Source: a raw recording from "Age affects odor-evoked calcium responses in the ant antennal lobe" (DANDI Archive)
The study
The authors image the antennal lobe of living clonal raider ants (Ooceraea biroi) during odour stimulation, to ask whether odour coding differs between young, nurse-like ants (about two weeks old) and older, forager-like ants (about two months old). Odours are five general odorants and two alarm pheromones, at 3% or 48% in paraffin oil.

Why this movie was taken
It is one recording of that collection, not chosen for what it shows. An 18-day-old worker receives 48% 4-methyl-3-heptanone, an alarm pheromone, triggered from 2.4 to 7.4 s. GCaMP6s, in Orco-positive olfactory sensory neurons, reports calcium in their axons in the glomeruli. Two-photon imaging of the right antennal lobe; up is lateral, right is anterior, though the picture may be rotated or mirrored. Top row: mean of 4 planes 25-70 µm deep; bottom: 4 planes 85-130 µm deep. Left: fluorescence. Right: dF/F against the first 3 volumes (dark grey none, brighter a rise, darker a fall). 40 volumes, 1.21 s apart, 0 to 47.18 s; 0.385 µm per pixel. Only 8 of 33 planes are shown, smoothed and aligned in x and y. Depth motion can cause flicker or mottling, and bleaching slow dimming; neither is corrected.

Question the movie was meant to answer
Does glomerular calcium signal change around the odour stimulus in this young ant, and if so where, when and in which direction?

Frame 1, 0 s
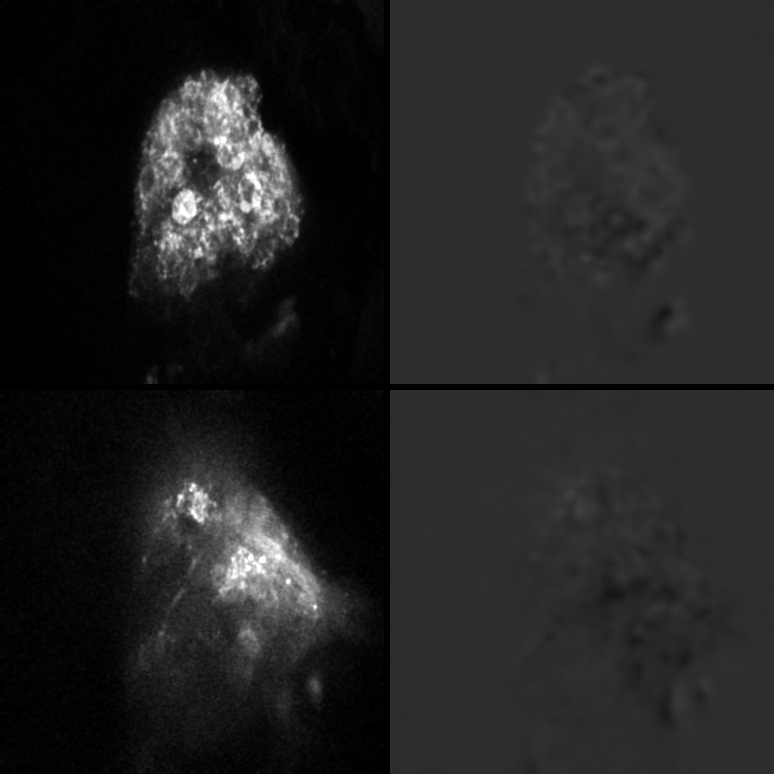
The olfactory sensory neurons are at their pre-odour baseline, with 4-methyl-3-heptanone still 2.4 s away. Their cell bodies lie in the antenna, and what we see here is their axons in the antennal lobe. In insects generally, neurons with the same odorant receptor converge on the same glomerulus, where they synapse onto projection neurons and local interneurons. Odorant binding opens receptor-Orco cation channels, spikes travel down the axon, and calcium enters the terminals and drives transmitter release. GCaMP6s reports that presynaptic calcium, so the pattern of responding glomeruli shows the sensory input, not the output of the lobe.

In the shallower planes, axon terminals outline many tightly packed glomeruli, often as bright rims around dimmer cores. A few glomeruli are much brighter, which could mean denser innervation, more indicator or higher resting calcium. Deeper, labelled clusters lie beside a fibrous band on the anterior side, probably axon bundles entering the lobe, though scattering blurs this level.

dF/F is nearly flat in both depth ranges, as expected because this volume is part of its own baseline; faint mottling most likely reflects noise and slight movement. The test is whether the alarm pheromone recruits a few glomeruli or many, and whether their calcium rises or falls.

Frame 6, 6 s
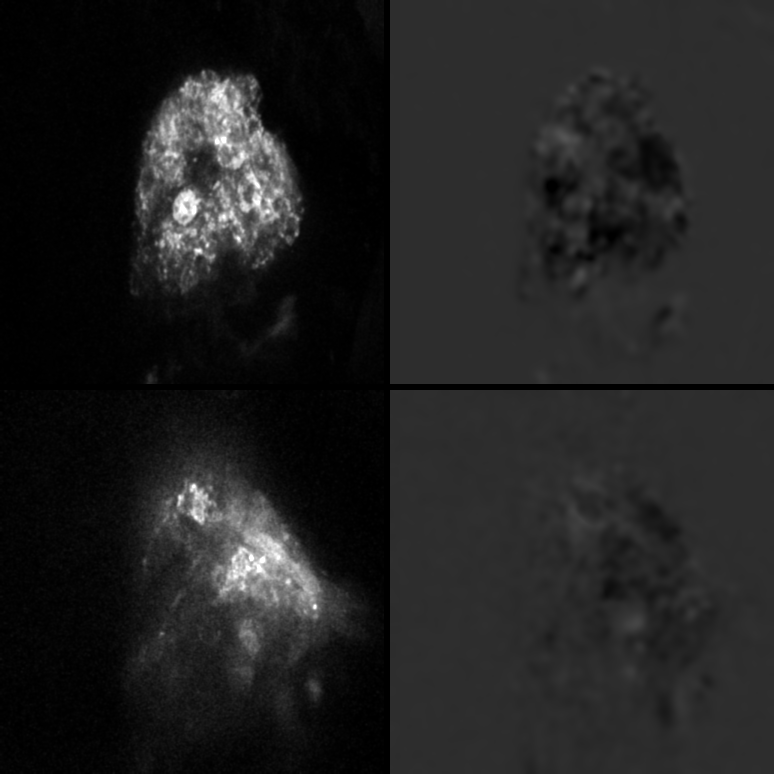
With the alarm pheromone on, sensory input is probably changing in opposite directions in different shallow glomeruli. Axons in a small posterolateral patch gain signal, flat at 4 s but nearly 20% above baseline at 5 to 6 s, as expected if the odorant opens their receptor-Orco channels. Over the same volumes an anterior-edge patch falls about 13%, then 18%. A second trial with this odour in the same ant shows both changes in the same places at 5 to 6 s, so an odour response is likely; a trial with 4-methyl-3-heptanol, though jumpy, shows neither clearly.

A fall requires resting calcium to lose. In Drosophila some odorants silence receptors that are active at rest (PMC5676773), and GABA can inhibit the terminals themselves (PMC4994068); this movie cannot separate these.

The medial and posterior falls, also 15 to 20%, are less secure. The medial glomeruli brightened briefly at 2 s before dimming, and similar medial falls occur in the other two trials, one of them by 2 to 4 s. The deep anterior margin dims only at 4 s, so the tissue is already shifting in depth. The brightest glomerulus barely changes, and deeper axons show only weak, mixed changes.

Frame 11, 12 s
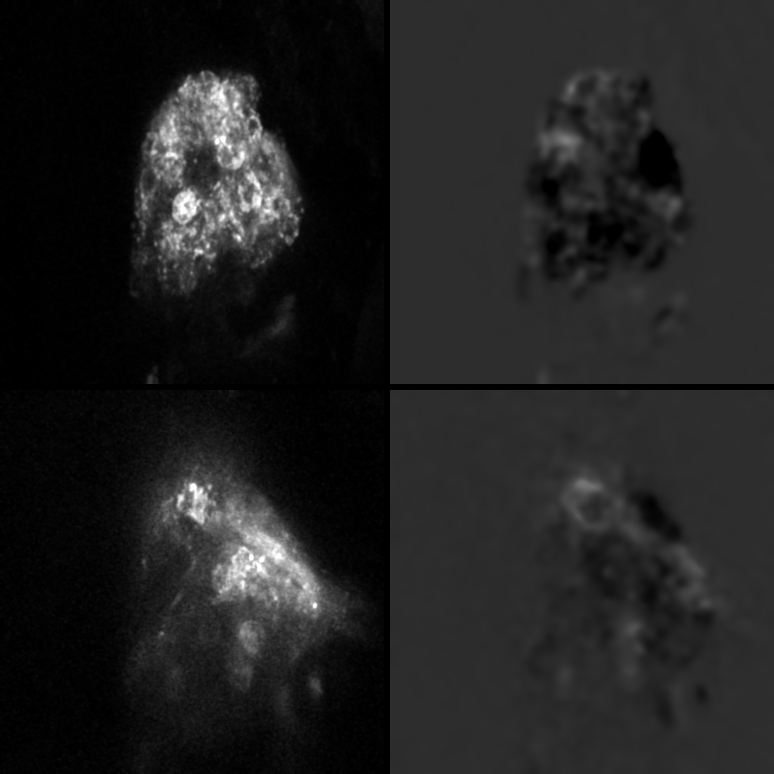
Two groups of sensory axons now look excited and one looks suppressed. The posterolateral rise keeps growing after 6 s, roughly doubling to nearly 40% by 8 s, and holds there to 12 s, almost 5 s after the odour command ended. Its outline changes little, so a gain of calcium fits better than new tissue entering the planes. Lingering odorant or slow receptor and calcium recovery could sustain it.

One deep medial glomerulus jumps about 50% between 6 and 7 s and fills as a whole disc, then is only about 10% above baseline by 10 s. It is probably odour-driven: in the second trial the same glomerulus rises even more over the command. There it stays high past 12 s, so the quick fade here may include depth movement as well as calcium clearance.

The anterior-edge patch deepens from about 23% below baseline at 7 s to 33% at 12 s, its internal pattern dimming in place. The second trial repeats this closely, which favours inhibition of those axons over bleaching or displacement alone, though it shows no recovery yet.

Displacement is more plausible where the deep lateral cluster gains a bright rim around an unchanged core, and where the fibrous band slowly brightens.

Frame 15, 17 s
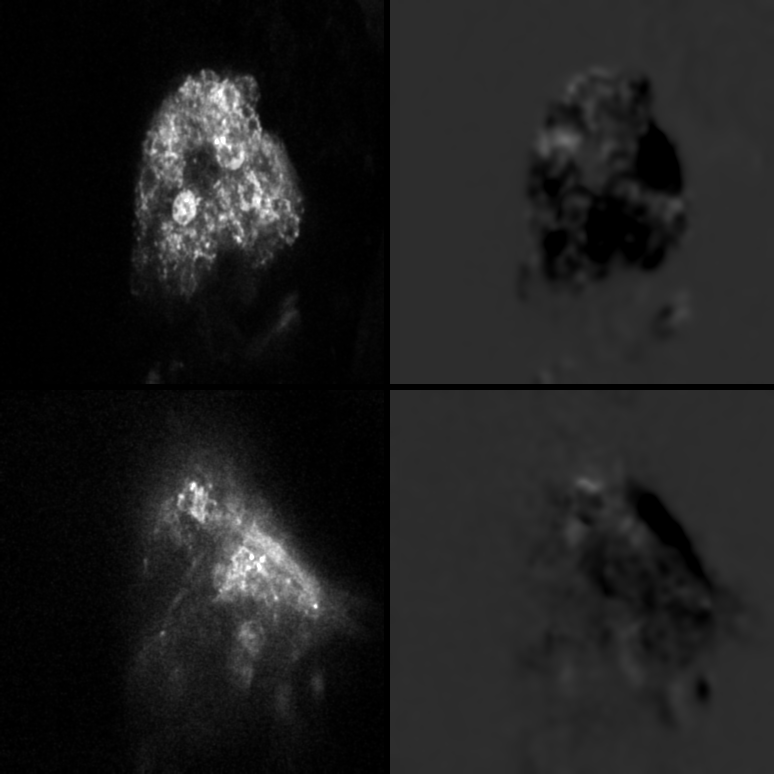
The antennal lobe is now shifting in depth, on top of changes that began with the odour. In the deep planes, the loss beside the anterior patch extends within one volume, between 16 and 17 s, into a long strip along the outer edge of the fibrous band, whose earlier brightening disappears. A sharp strip following a tissue border fits the edge moving out of the sampled planes better than axons silenced together.

This complicates the deep medial glomeruli. The one that rose at 7 s is up again by 30 to 45% at 15 to 16 s and back near baseline at 17 s, and a neighbour flashes with a sharp outline at 15 s alone. With no odour commanded, these could be spontaneous activity or a lasting response, but they come and go as the deep planes change, so movement is at least part of them.

In the shallow planes the posterolateral rise has eased only to about 30%, and the anterior patch is almost 40% below baseline. Both outlast the command by nearly 10 s, longer than its timing alone predicts; lingering odorant or slow recovery could hold them. The medial falls have deepened and merged across neighbouring glomeruli. They are less specific, and bleaching or drift could account for much of them.

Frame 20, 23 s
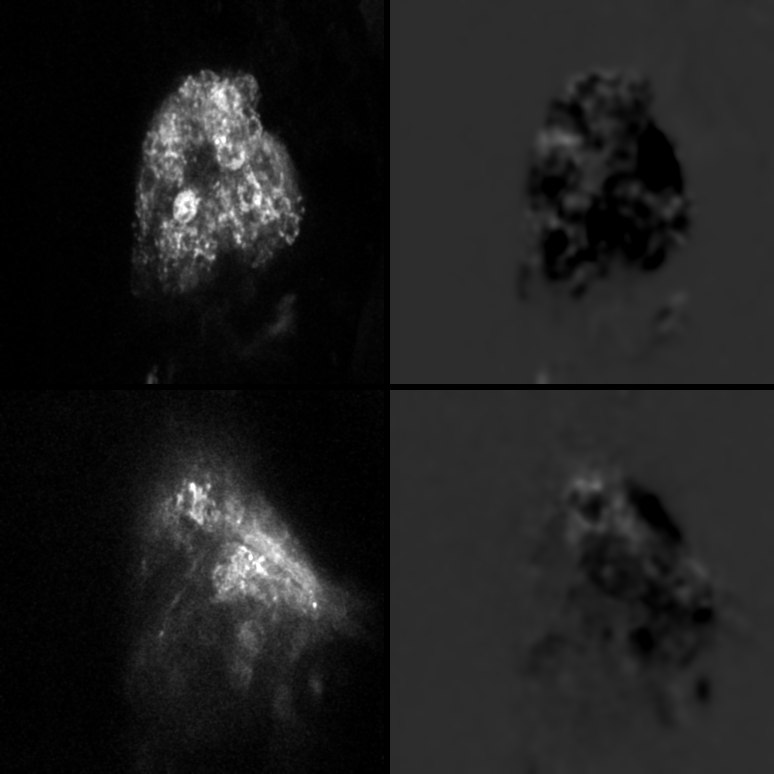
The antennal lobe is probably still moving in depth, and this explains the changes at its deep anterior border better than calcium in the axons does. The deep strip of loss along the fibrous band shortens at 18 s, becomes longest and widest at 19 s, shrinks again by 21 s and then only fluctuates. In the same 19 s volume, the shallow anterior and medial losses ease briefly. A border sliding through the sampled planes could trade signal between depths like this, whereas odour-driven inhibition has no obvious reason to jump back and forth some 12 s after the command ended.

The deep medial glomerulus that rose at 7 s now flickers with the border: about 20% above baseline at 18 s, below it at 19 s when the strip is widest, slightly up at 21 s and below again by 22 to 23 s. Movement can make these swings, so they are not evidence of spontaneous firing.

Beneath the flicker, two shallow changes that began during the odour persist to 23 s: the posterolateral rise, still about 25% up, and the anterior loss, almost 40% down. The rest of the lobe has dimmed about 16%, as bleaching might do, so against it the posterolateral patch has hardly faded. Neither shows a recovery timed to the end of the odour.

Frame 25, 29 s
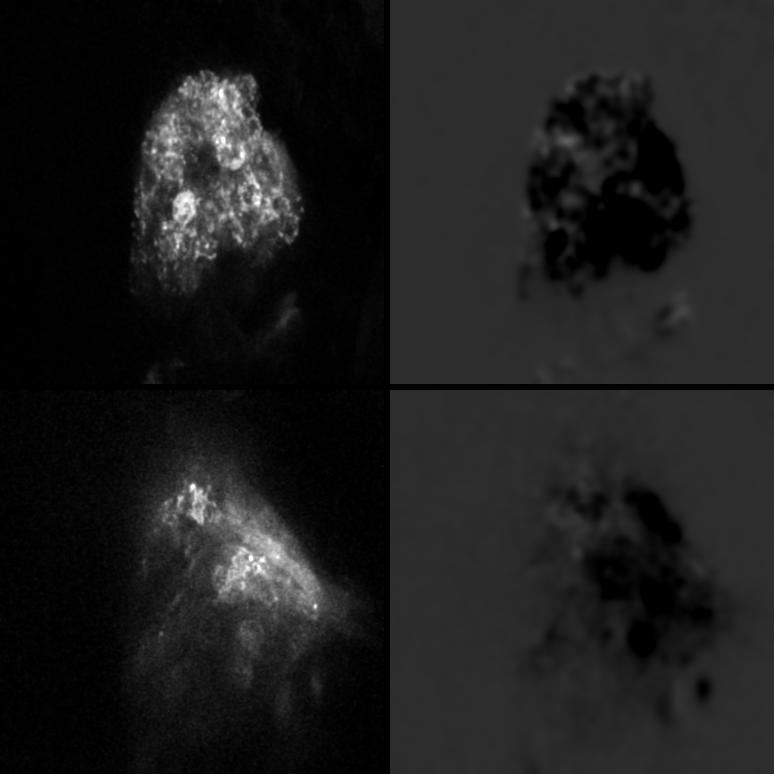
The antennal lobe keeps losing signal almost 22 s after the odour command ended, and much of that is now shared by the whole lobe, about 21% down at 29 s. Bleaching probably contributes: another ant given the same odour, in a steadier recording, dims gradually and almost evenly. Continued displacement adds to it, since shallow outlines increasingly differ from those at the start. The shallow medial losses merge into a broader area by 29 s, and posterior and lateral patches are also darker.

At 28 s the shallow glomeruli briefly look more like their starting outlines, as if the lobe had slid back toward its first depth. The medial loss eases, but the anterior patch is still about 34% down and the posterolateral patch about 15% up. Displacement alone therefore does not explain these two; slow change in axonal calcium remains the better candidate.

The posterolateral rise weakens in step with the lobe, so bleaching may be eroding it more than falling calcium. The deep cluster beside the fibrous band dims and the lateral cluster loses most of its bright rim only in the last volume, too short to call lasting. A deep medial brightening at 28 s is also gone one volume later.

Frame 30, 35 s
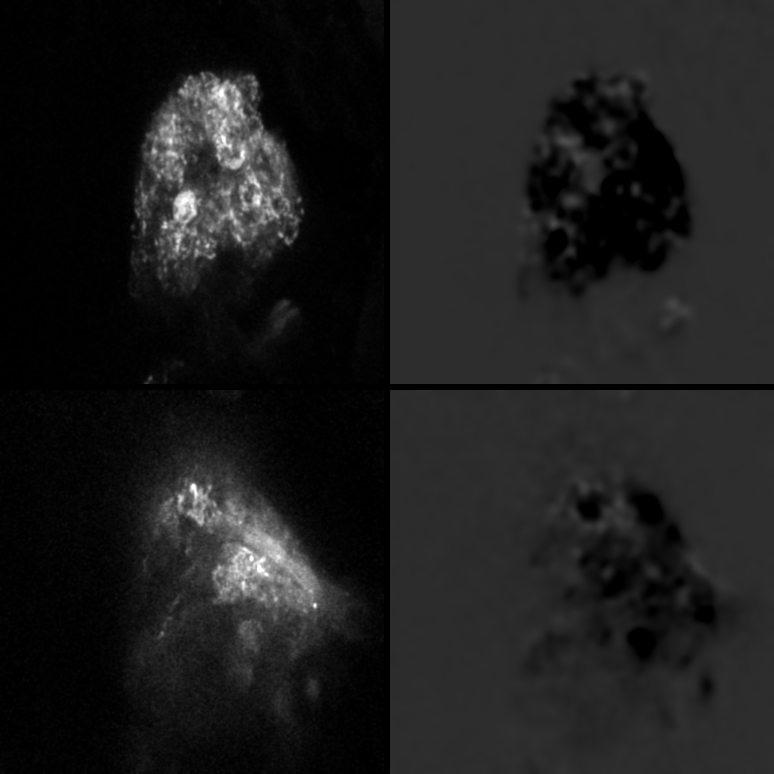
The antennal lobe is probably still shifting in depth, while its sensory axons show no recovery timed to the odour. The deep cluster beside the fibrous band regains signal at 30 s and then stays near that level to 35 s. Bleaching cannot reverse, so it does not explain the dip at 29 s. The deep lateral cluster also regains its bright rim by 30 to 31 s around a core that darkens by 33 s, and a thin bright line appears along the outer edge of the band.

Some deep losses are steadier. A round medial glomerulus, the one that rose at 7 s, stays more than 30% below baseline, as does the anterior patch. The glomerulus may have slid out of the sampled planes or its axons may hold less calcium than before the odour; bleaching alone seems too small for so large a loss.

In the shallow planes the anterior and medial losses now join through narrow bridges, 28 s after the command ended, and about 40% of the lobe is at least a quarter below baseline. A labelled structure outside the lobe also changes outline repeatedly, consistent with moving tissue. The posterolateral rise is only 10 to 15% by 35 s, but the lobe around it has dimmed further, so its axons still stand out against their neighbours.

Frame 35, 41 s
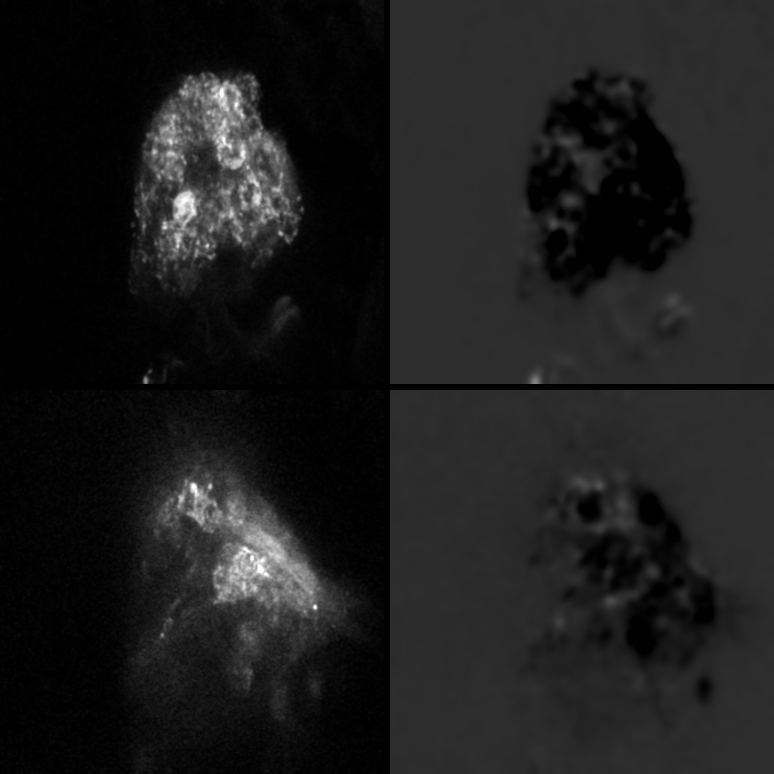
The antennal lobe is still being nudged in depth, while its shallow axons keep losing signal, with no recovery 34 s after the odour command ended. At 36 s nearly the whole deep level dims at once and the lateral cluster loses its bright rim, yet the rim is back by 38 s. In that same volume the shallow glomeruli briefly regain outlines closer to those at the start, then lose them again. Axon bundles and separate clusters falling together while the shallow cut changes fit a brief displacement better than synchronized silencing, perhaps from muscle or gut movement, though this movie cannot show the source. A smaller deep dip follows at 40 s.

Labelled structures outside the lobe also change: one alters its outline at 40 s, and another at the medial edge of the field brightens at 41 s.

Beneath this, the shallow anterior and medial losses and the round deep dark patch persist; about half the shallow lobe is now at least a quarter below baseline. The posterolateral patch is close to its starting brightness, but the lobe as a whole is about 25% dimmer, so these axons remain brighter relative to their neighbours. If bleaching is shared evenly, their calcium has faded only partly since 12 s, slowly and without any step at odour offset.

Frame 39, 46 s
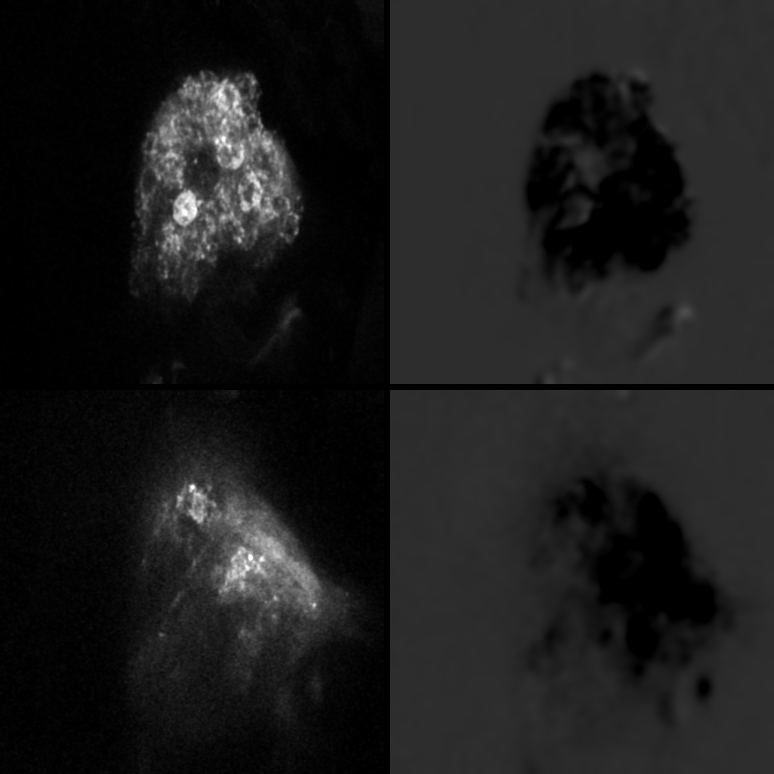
The antennal lobe is probably still being jolted in depth, and 39 s after the odour command ended its axons show no abrupt recovery. The deep axon bundle and neighbouring clusters dim together at 42 s, largely regain signal by 44 s, begin to dim again at 45 s and fall broadly at 46 s. With the dips at 29 and 36 s, the larger losses recur every 4 to 7 s, which could reflect repeated body or gut movement, though the source is not visible.

The 46 s jolt also reaches the shallow level: several glomeruli have crisp rims, the brightest has a smoother outline, and a labelled structure outside the lobe lengthens into a thin streak. Calcium could change brightness but not all these outlines, so the tissue is being cut at a different depth. The new outlines are closer to those at the start, so the shallow lobe has probably slid back toward its original position.

Some posterior and anterior losses ease slightly with that slide, so displacement had contributed to them. Most of the shallow loss remains, leaving bleaching and lower resting calcium. The anterior loss exceeds the lobe-wide dimming by less than it did at 17 s, which would fit slow recovery of inhibited axons once bleaching is allowed for, but movement makes this uncertain.

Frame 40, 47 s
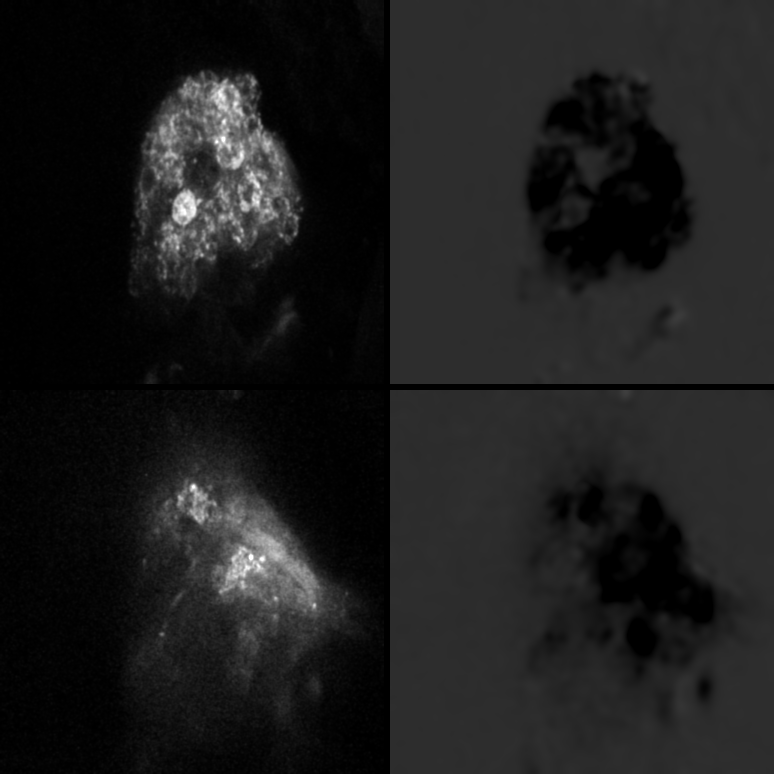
The deep axons partly rebound from the 46 s jolt, while the shallow lobe stays near its new position. Within one volume the deep loss breaks from a nearly continuous area into separate patches, as the lateral part of the axon bundle and the tissue around the lateral cluster regain signal. The labelled structure outside the shallow lobe shortens again in the same step. Shallow outlines do not return to those of 45 s; they now resemble the start more closely than at any time since about 15 s.

At that nearly matched depth most shallow losses and the round deep medial patch remain. Lasting displacement can explain only part of them, so bleaching, and perhaps lower resting calcium, must contribute.

For this young ant, the alarm pheromone probably did change sensory input in a few places. The posterolateral rise and the anterior fall both began about 5 s into the recording, during the command, and the deep medial rise peaked near 7 s. All three recur in a second trial with the same odour in this ant. None ends with the odour: the posterolateral patch has slowly sunk below its starting brightness, and the anterior patch is still about a third down. The medial falls are not specific to this odour, and weak responses elsewhere could be hidden by movement.

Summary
Olfactory sensory neurons carry odour signals from the antenna along axons into antennal lobe glomeruli, where calcium entry triggers transmitter release. GCaMP6s reports calcium on this input side only.

At 0 s the lobe was at baseline. During the 2.4-7.4 s odour command, a small posterolateral shallow patch rose from about 5 s to nearly 40% by 8-12 s, and an anterior-edge patch fell about 33% by 12 s. A deep medial glomerulus rose about 50% at 7 s and had mostly faded by 10 s. Medial and posterior glomeruli also dimmed. Losses then spread until about half the shallow lobe was at least a quarter below baseline by 41 s, when the posterolateral patch was back near its starting brightness.

Deep strips and dips at 17, 19, 29, 36, 42 and 46 s, with changing outlines, fit depth movement. At 46-47 s the shallow outlines again resemble the start, yet most losses remain. Bleaching, and perhaps lower resting calcium, therefore explain more of the shallow loss than displacement does.

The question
Yes, probably, in a few places and in both directions. The posterolateral rise and the anterior fall begin at about 5 s, during the odour, and keep their outlines through 12 s. The deep medial rise peaks near 7 s. A second trial with the same odour in this ant repeats all three in the same places, with a larger and longer deep rise. A trial with 4-methyl-3-heptanol, judged in its steadier volumes, shows no clear posterolateral rise or anterior fall, but does show the medial fall. The medial fall is therefore probably not specific to this odour.

None of these changes stops with the odour. Against the dimming lobe, the posterolateral patch stays about 40% up until nearly 30 s and then declines; the anterior loss shrinks slowly. Another ant given this odour shows no shallow rise, only a small deep one near 6 s, so the pattern may not be shared, or its glomeruli may lie outside the sampled planes. Without an oil-only trial the link to odour stays probable, and one ant cannot address age.

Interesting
1. The posterolateral input outlasts the odour command by more than 20 s. Lingering odorant at this high dose, or slow receptor and calcium recovery, could sustain it. Confidence is moderate that it is odour-driven, low for the cause of its length. Lower doses, brief pulses and measured odour at the antenna would test this.

2. The anterior axons lose calcium signal while neighbours gain it. In Drosophila, odorants can silence receptors that are active at rest (PMC5676773), and GABA inhibits sensory terminals (PMC4994068). Confidence is moderate that the fall is neural, low for the mechanism. Blocking GABA receptors, or recording from the antenna, would separate the two.

3. Deep axons and structures outside the lobe shift together, with larger dips every 4-7 s late in the recording. The deep medial glomerulus flickers with these shifts, so its late swings are poor evidence of spontaneous firing. Muscle or gut movement could drive them. Confidence is moderate for movement, very low for a link to alarm. A calcium-insensitive second fluorophore, all 33 planes aligned in depth and simultaneous body video would test it.

